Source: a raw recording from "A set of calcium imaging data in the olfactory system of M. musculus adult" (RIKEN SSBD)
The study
In vivo two-photon GCaMP imaging of sensory neuron cell bodies, their axon terminals in olfactory bulb glomeruli, and mitral/tufted cells, comparing activity under different nasal airflow patterns and during odors at several dilutions.

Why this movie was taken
It is one recording of many, not chosen for its content, and may be uneventful. It films mitral/tufted cells in the olfactory bulb of a living mouse (dendrites in glomeruli, inferred). Odor is 'Hex' (hexanoic acid or hexanal, unsure) 1:100, with continuous airflow instead of sniff pulses; both are inferred from file labels, and the odor itself may be pulsed. A companion trial uses periodic airflow, one artificial sniff per 0.6 s. Stimulus times are not recorded; odor onset at about 54 s is only inferred from other trials in the series. Both panels show the same 509 x 24 µm strip. Top: GCaMP fluorescence (gray, brighter when calcium rises). Bottom: dF/F against the 47-52 s mean: black no change, red +30%, yellow +80%, white +150% or more, blue -25%, cyan -50%. There are 207 frames, 0.106 s apart, each the mean of 3 scans, from 47.0 to 68.8 s of a 76 s recording. Blurred; no motion or bleaching correction.

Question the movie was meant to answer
Does mitral/tufted cell calcium signal change around odor delivery under continuous airflow, and if so where, when and in which direction?

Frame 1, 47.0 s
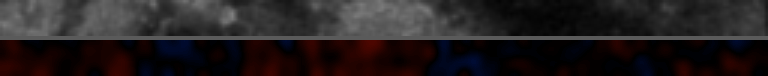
Mitral and tufted cells are the olfactory bulb's output neurons. Each typically sends one apical dendrite into a single glomerulus, where its tuft receives glutamate from sensory axons that all express the same odorant receptor. Periglomerular and other local interneurons inhibit these tufts, so an odor can either raise or lower their calcium. GCaMP brightens when calcium enters during spikes and synaptic depolarization. The brighter patches, tens of micrometres across, are probably dendritic tufts packed into several glomeruli. The dark stretch between them holds little labelled, in-focus neuropil, and a small compact bright spot could be a tufted cell body or a thick dendrite.

Sniffing normally delivers odor in pulses that synchronize sensory input, and airflow alone can drive some sensory neurons mechanically. Steady flow removes that rhythm, so this trial probes whether odor still changes output-cell activity, and in which glomeruli.

For now the cells are at rest, about 7 s before the inferred odor onset. Calcium in the central and leftmost patches sits slightly above its 47-52 s mean, and narrow zones beside them sit slightly below. Such weak deviations fit spontaneous activity, but noise or slight brain movement could produce them too, and the resting brightness also reflects how much GCaMP each region contains.

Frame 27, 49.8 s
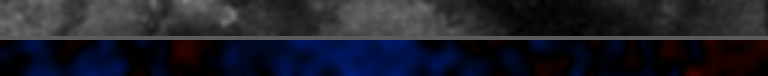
The output neurons stay in their resting state, with calcium wandering weakly around the baseline and no sustained response. Tufts in the central glomerulus start slightly above their mean, waver, and by 49.8 s sit perhaps a tenth below it across almost the whole patch. Because this period lies inside the baseline window, deviations in both directions are expected.

The dip's near-uniform spread over the patch could mean that its tufts lost some spontaneous drive together. In other work, mitral and tufted cells sharing a glomerulus are coupled by gap junctions and glutamate spillover, which tends to synchronize them. But the dip also reaches neighbouring regions on one side, so a small focus shift is equally plausible.

Near the compact bright spot, one zone rises briefly at 48.4 s and is back near baseline by 48.8 s. It could be a short spontaneous burst, but a single weak blip cannot be separated from motion or noise.

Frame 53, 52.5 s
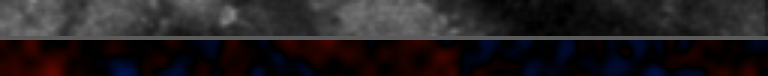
The mitral and tufted cells are still at rest, with no sustained calcium response as the baseline window closes and the inferred odor onset approaches. Tufts in the central glomerulus do not hold any level: they flick up together by about 10% at 50.1, 50.7, 51.4 and 52.0 s, each time for only 0.1-0.2 s, with dips of 5-8% between the earlier ones. The earlier dip was therefore part of ongoing fluctuation and not lasting inhibition. Both halves of the tuft area flicker together, as expected if its cells share spontaneous sensory drive, and the irregular spacing shows no strong sniff-like rhythm under steady airflow.

The leftmost glomeruli do not follow the same course: the outermost has its own brief rises, near 51.2 and 51.9 s, and neither left glomerulus tracks the centre. This rules out a uniform brightness change and fits tufts fed by different receptor inputs fluctuating separately. The tissue hardly moves sideways, so movement is a weaker explanation, though brief shifts in depth are not excluded. Any odor response will have to outlast or exceed these swings to be convincing.

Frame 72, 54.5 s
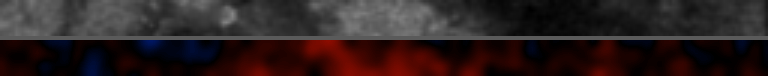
The output neurons show no sustained response yet, although the inferred odor onset at about 54 s has probably just passed. Tufts in the central glomerulus dip about 5% at 52.8 s, rise briefly by about 10% at 53.5 s, settle near baseline, then rise to roughly 10% above their mean at 54.5 s. This last rise could be the start of sensory drive, but it is no larger than the earlier swings, so it must persist to count.

The two leftmost glomeruli fluctuate separately. The outer one is raised by about 10% around 53.0-53.2 s and again, by about 14%, at 54.3 s, while its neighbour stays near or below baseline. The neighbour has its own rise of 5-9% at 53.6-53.9 s and is slightly below baseline by 54.2 s. The change of sign falls at the dark gap between them, as expected if each tuft population follows its own input. Rises this brief would fit short spontaneous bursts read by a fast indicator, although small shifts in depth cannot be excluded.

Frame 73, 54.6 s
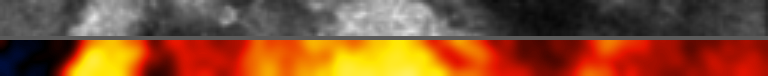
The output neurons now respond abruptly. Within about 0.1 s, calcium in the central glomerulus's tufts climbs from roughly 15% to 80-90% above baseline, and the inner of the two leftmost glomeruli jumps from near baseline to about +80%. This far exceeds the earlier swings and comes near the inferred odor time, so odor-evoked sensory input is the likely cause. Glutamate from sensory axons, probably amplified by external tufted cells, would depolarize the tufts and open calcium channels. The central rise at 54.5 s now looks like a possible leading edge.

The response is selective: the outermost left glomerulus stays near or slightly below baseline, with a sharp border against its active neighbour. That argues against a uniform brightness change and fits a receptor insensitive to this odor, or local inhibition. Between and beyond the strong glomeruli, neuropil rises more weakly, mostly 20-50%, through milder drive or out-of-focus fluorescence. Steady airflow evidently does not prevent a fast onset.

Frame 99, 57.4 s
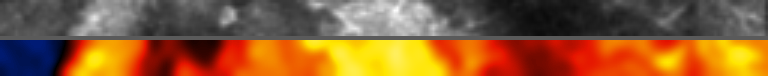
The output neurons respond in a regular rhythm: under nominally steady airflow, calcium in each responsive glomerulus now rises and falls about every 0.6 s. The central tufts pulse five times, to about +145% at 54.8, 55.4 and 56.0 s and about +125-130% at 56.6 and 57.2 s, sinking to +55-95% in between. Nothing this strong or regular occurred at rest, so a rhythm imposed from outside is likely, most simply odor delivered in pulses, each giving a fresh burst of sensory glutamate. Residual flow pulsation is possible too.

The glomeruli share the rhythm but not its phase. The inner left glomerulus answers hardest at first, peaking near +140% at 54.7 s, then gives pulses of about +75% that peak 0.1-0.2 s after the centre's. The far-right dendrites lag slightly at onset but reach +105% by 54.8 s and about +134% by 55.4 s; by 57 s their peaks come about 0.2 s before the centre's. The glomeruli therefore appear opposed at some moments simply because they are offset in the cycle. Comparable glomerulus-specific timing occurs in glutamate input to these cells (PMC8059884), so receptor and sensory-axon kinetics could set it, with local inhibition a second candidate.

The outermost left glomerulus never joins and drifts to about 8% below rest by 57.4 s, a small dip that could be weak inhibition or reduced input.

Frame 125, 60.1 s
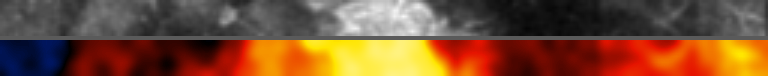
The output neurons keep following the 0.6 s rhythm nearly 6 s after onset, with slowly shrinking pulses. The central tufts pulse five more times, at 57.8, 58.3, 58.9, 59.5 and 60.0 s, the peaks easing from about +120% to +100% and the troughs staying near +55-65%. Pulses in the inner left glomerulus fall from about +70% to +58% and return to about +13% between them. Far-right peaks decline from about +105% to +85%. Shrinking peaks with preserved timing fit gradual receptor adaptation or building inhibition more than loss of the stimulus.

The phase order holds from pulse to pulse: the far-right dendrites peak about 0.1-0.2 s before the centre and the inner left glomerulus about 0.2 s after it. This reproducible offset accounts for the apparent alternation between glomeruli, so competition between them need not be invoked. Brain movement is also unlikely to produce it, because tissue structure shows no matching sideways motion.

The outermost left glomerulus sits about 5% below rest, apart from one brief rise to about +14% at 58.2 s. Weak lateral inhibition or a small loss of its own sensory drive could lower it; it does not share the rhythm clearly.

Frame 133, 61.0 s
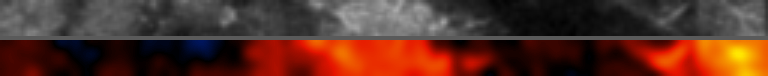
The rhythmic drive to the output neurons stops between about 60.4 and 60.8 s, and calcium begins to fall across the field. The inner left glomerulus gives its tenth and last pulse, about +50% at 60.4 s, and is at baseline by 60.8 s. The central tufts drop to about +58% at 60.5 s, make one weaker rise to about +68% at 60.7 s, then decline with every frame to about +38% by 61.0 s. The far-right dendrites rise to about +87% at 60.7 s and still stand near +60%, so some output cells remain strongly driven.

Ten regular pulses and then silence over about 6 s look more like the end of a pulsed odor than adaptation or accumulating inhibition, although without stimulus times odor offset cannot be confirmed. The weaker last rise in the centre and far right could be residual odor or slow clearance from the mucus.

The outermost left glomerulus moves from about 6% below baseline to about 8% above it as the drive stops. That would fit release from weak odor-evoked inhibition or recovery of its sensory input, though the change is little larger than its resting swings.

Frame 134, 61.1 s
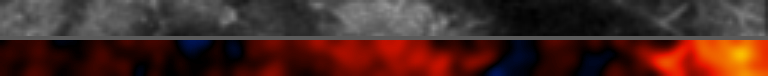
The output neurons of the central glomerulus keep losing calcium. Their tufts fall within about 0.1 s from just under +40% to roughly +18%, and the neuropil on the side toward the inner left glomerulus loses about half of its remaining signal. Less sensory glutamate, or stronger local inhibition, lets calcium pumps outpace entry. The drop is no faster than those between earlier pulses, such as +142% to +96% in 0.1 s at 55.5 s, so calcium clearance and this indicator's own decay can account for it without brain movement.

The far-right dendrites ease only slightly and stay near +60% at their core, so calcium is not yet cleared everywhere. Slower loss of sensory drive, weaker inhibition or slower calcium clearance could sustain them. Both left glomeruli remain within about 10% of baseline, so neither rebounds strongly as the centre fades. Small dips in the dim neuropil between the centre and the far right are too weak to call inhibition. This step alone does not prove odor offset, but the inner left glomerulus has already missed the pulse expected near 61.0 s.

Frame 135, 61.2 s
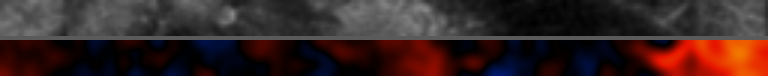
The central glomerulus's output neurons have nearly returned to resting calcium. Their tufts fall to roughly +10% on the side nearer the far-right dendrites and to within a few percent of baseline on the opposite side. The decline has been unbroken since 60.9 s, which rules out random flicker and suggests that excitatory drive has stopped or been overridden by inhibition, leaving pumps to clear the calcium. Its speed matches the falls between the earlier pulses, so it needs no focus drift.

The far-right dendrites also ease, from about +60% to +50% at their core, yet remain clearly raised. Their slower decline would fit longer-lasting sensory drive, different inhibition or slower calcium clearance, although a shared fall in odor could underlie both declines. The inner left glomerulus hovers around baseline and its outer neighbour slightly above it. Scattered dips of under 10% elsewhere are no larger than resting fluctuations, so they do not show inhibition.

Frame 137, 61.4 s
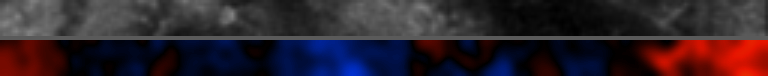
The output neurons of the central glomerulus overshoot rest: within about 0.2 s, calcium in most of their tufts falls from slightly above baseline to 5-15% below it. The dip begins at the tuft edge and neuropil toward the inner left glomerulus and spreads across the tufts, while the side nearer the far-right dendrites only returns to about baseline. Clearance of odor-evoked calcium would only restore the resting level, so a true undershoot means that spontaneous activity present during baseline has been suppressed. Loss of tonic sensory drive, lingering periglomerular inhibition or afterhyperpolarization could do this. The dip is only slightly deeper than the resting swings, so it must persist to count. No further pulse appears when the 0.6 s rhythm would next have brought one, so the central drive has stopped.

The far-right dendrites keep relaxing, from about +40% to +25% on average, as expected if their drive is also fading. The outermost left glomerulus instead rises to about +10%, which excludes uniform dimming and fits modest release from inhibition, though this is little more than resting variation.

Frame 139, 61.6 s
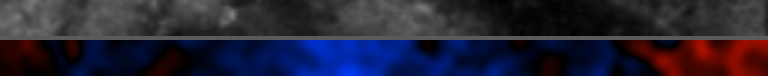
The output neurons of the central glomerulus stay below resting calcium, and the undershoot now covers nearly all of their tufts. The side nearer the far-right dendrites, at about baseline at 61.4 s, slips to about 10% below it, while the deepest part reaches about 20% below. Persistence over several frames favours real suppression of spontaneous activity, through reduced sensory drive, lingering local inhibition or afterhyperpolarization, over single-frame noise. The fall continues smoothly through the resting level, as if calcium were relaxing toward a new, lower floor. The deepest part lies near the tuft border and grades into dimmer neuropil, so diffuse inhibition and a slow local focus change both remain possible.

The far-right dendrites continue to lose calcium, from about +26% to roughly +14%. This steady decline fits calcium clearance as excitation wanes, later than in the centre. The outermost left glomerulus peaks at about +14% at 61.5 s and falls back to near baseline by 61.6 s, as briefly as its resting bursts, so the case for release from inhibition weakens. Its inner neighbour stays near rest.

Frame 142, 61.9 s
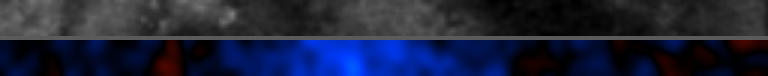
The last odor-driven output cells now return to rest while the central glomerulus stays suppressed. The far-right dendrites lose their remaining calcium step by step, from about +14% to a patchwork within a few percent of baseline at 61.9 s. They have roughly halved every 0.2-0.3 s since 61.2 s, a pace that fits clearance by pumps and the decay of a fast GCaMP after excitatory drive has largely stopped. All responding glomeruli are now off, about 7.3 s after onset, consistent with odor removal, though the stimulus time remains unknown.

Calcium in the central tufts sinks slightly further, to about 20% below rest on average and 25% at its deepest. The far-right region shows no comparable undershoot so far, and the left glomeruli vary only within resting noise, so bleaching or general dimming cannot explain the central one. Reduced sensory drive or lingering inhibition is now more likely. The left glomeruli also keep their fine structure unchanged, so the whole field has not shifted in depth, though a change confined to the centre is not excluded.

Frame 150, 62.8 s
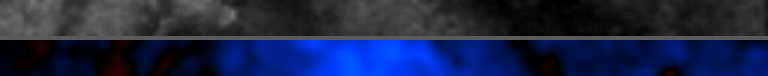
The central glomerulus's output neurons are held below their resting calcium, and the suppression levels out instead of recovering. Their tufts now average about 25% below baseline, slightly more at the deepest, and the dip has extended through the tufts toward the far-right dendrites. It has lasted about 1.4 s, well beyond the resting swings, and fills the tuft area instead of centring on its border. The fall since 60.9 s follows one smooth decay of about 0.4 s toward this lower floor, as expected if the drive stopped and resting activity did not resume. This favours sensory input falling below its resting level, or lingering periglomerular or granule-cell inhibition; afterhyperpolarization could add to the start. Slow focus drift is less likely but not excluded.

The far-right dendrites, near baseline at 61.9 s, slip steadily to about 9% below it by 62.8 s. This exceeds their resting variation of a few percent and looks like a weaker, later undershoot matching their later response; the dim neuropil nearby falls less. Both left glomeruli stay near rest, so the suppression remains regional.

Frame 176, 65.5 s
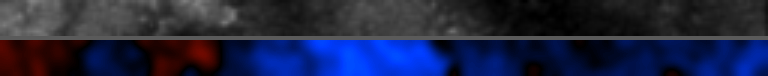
The central glomerulus's output neurons settle into a steady suppressed state: their tufts hold about 25% below resting calcium, nearly 30% at the deepest, now for about 4 s since the undershoot began. A plateau this long outlasts GCaMP decay, so spontaneous activity probably remains reduced. Sensory axons releasing less glutamate than before the odor could do this, for example if adaptation reduced tonic drive from steady airflow, as could prolonged local inhibition. In other work, suppressed mitral and tufted calcium during odors was nearly always matched by reduced glutamate input (PMC8059884), which lends some weight to the first.

The border toward the far-right dendrites is sharper than the opposite one: neuropil just beyond the tufts is about 10% below rest. This favours a mainly glomerulus-specific effect. The far-right dendrites settle about 12% below rest, so they too are mildly suppressed.

The compact bright spot, about 10% below rest at 62-63 s, climbs back to within 5% of it, and the zone beside it and the outermost left glomerulus rise about 5% by 65.5 s. The inner left glomerulus dips about 10% at 64.9-65.1 s and partly recovers. Apart from the spot's slow recovery, these swings match resting fluctuations, so they are not convincing rebound activity.

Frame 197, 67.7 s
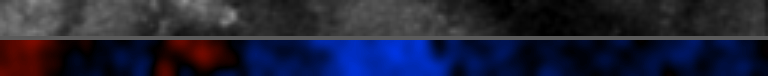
The central glomerulus's output neurons remain suppressed about 6 s after the undershoot began, with a first hint of recovery. Their tufts hold about 25% below resting calcium, ease to about 20% below around 66.7-66.9 s, return to about 24% below by 67.3 s and begin to rise again at 67.7 s, to about 18% below. The flank toward the inner left glomerulus eases from about 12% to 7% below rest. The far-right dendrites rise at the same moment, from about 12% to 5% below rest. A rise shared by glomeruli points to common spontaneous or airflow drive reaching the suppressed cells. Suppression lasting this long fits reduced tonic sensory drive or prolonged inhibition better than a brief afterhyperpolarization; slow focus drift remains possible.

The compact bright spot has climbed back to about rest by 66.2 s, and the zone beside it is usually 5-10% above rest from 66.6 s. This repeated small rise makes modest rebound activity plausible, although it is within reach of resting variation. The outermost left glomerulus shows brief rises of about 10%, as at rest.

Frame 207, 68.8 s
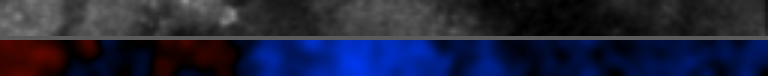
The central glomerulus's output neurons are still suppressed when the film ends, more than 7 s after the undershoot began, but less deeply than before. Calcium in their tufts rises briefly to about 12% below rest at 67.9 s, together with the far-right dendrites and the flanking neuropil, then settles near 19-20% below instead of the earlier 25%. The brief rise resembles the small spontaneous transients seen at rest, and the shallower level would fit slow return of resting activity, although one second is short for a trend. Reduced tonic sensory drive or prolonged local inhibition probably maintains this state, with focus drift not excluded.

The outermost left glomerulus and the zone by the compact bright spot both weaken around 68.1-68.3 s and rise again by 68.6 s, the outer glomerulus to about +17% at 68.7 s. Common spontaneous drive could produce such shared, brief swings, and they weaken the case for rebound activity near the bright spot. The far-right dendrites end about 7% below rest.

Overall, nominally steady airflow accompanied a fast, glomerulus-selective response of ten or eleven pulses about 0.6 s apart, each glomerulus keeping its own phase, followed by lasting suppression mainly in the central glomerulus. Linking either to odor timing remains an inference.

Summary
Mitral and tufted cells carry the olfactory bulb's output. Sensory axons excite their dendritic tufts within glomeruli, and local interneurons inhibit them; GCaMP reports the resulting calcium. From 47.0 to about 54.5 s these cells stayed near rest, with weak, brief fluctuations separate in each glomerulus. At 54.6 s calcium jumped to about +80% in the central and inner left glomeruli, peaking near +140% at 54.7-54.8 s; the far-right dendrites passed +100% at 54.8 s, while the outermost left glomerulus did not respond. The response was rhythmic: ten or eleven pulses about 0.6 s apart, until 60.4-60.7 s. Each responding glomerulus kept its own phase, the far-right dendrites leading the centre by about 0.15 s and the inner left glomerulus lagging it by about 0.2 s. Peaks shrank, in the centre from about +145% to +100%. The inner left glomerulus returned to baseline by 60.8 s, the centre by about 61.3 s and the far-right dendrites by 61.9 s. The central tufts then settled about 25% below rest, easing to about 20% below when the film ended at 68.8 s. Reduced tonic sensory drive or prolonged inhibition probably holds them there.

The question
Yes for calcium, by inference for odor. It rises in the central and inner left glomeruli at 54.6 s and in the far-right dendrites within 0.1-0.2 s more. It pulses every 0.6 s for about 6 s, then falls below rest from 61.3 s, by about 25% in the centre and 12% at the far right. The outermost left glomerulus shows no rise at onset and only a dip of about 5%. The rhythm is nearly absent before and after the response, so pulsed odor is the simplest explanation, although residual flow pulsation is possible. In the companion trial with periodic airflow the centre already pulses every 0.6 s before odor, at about seven times the amplitude seen here, so steady flow did remove most of the airflow-locked drive. Its onset, responding glomeruli, order of phases and later central suppression (to about 40% below rest) are similar. Stimulus times are unrecorded, there is one trial of each kind and no blank. Sideways motion is only about 0.1-0.2 µm; depth shifts are less well excluded.

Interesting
1. Each glomerulus keeps its own phase in the shared rhythm, so apparent opposition between glomeruli is mostly timing. Odor-specific latencies over a range of about 0.1 s are known in glutamate input to these cells (PMC8059884); the larger offsets here could come from receptor kinetics, odor sorption or local inhibition. Confident in the timing, unsure of the cause; test it with recorded valve times, sensory-terminal imaging and other odors.

2. Central suppression outlasts excitation. It persists for over 7 s and recurs more deeply in the companion trial, where the centre's airflow-locked pulses also disappear by about 64 s. Unchanged fine structure in the left glomeruli argues against a whole-field focus shift. This could mean adapted sensory drive or glomerulus-specific inhibition. Fairly sure it is biological; test it with sensory-axon or glutamate imaging, longer recordings and local GABA-receptor block.

3. Shut-off is staggered. After the last pulse the centre falls with a time constant of about 0.4 s and the far-right dendrites about 0.6 s, toward different floors. Confident in the timing here; lingering drive, inhibition or calcium clearance could set it. Test it with odor dilution series and measured odor concentration.

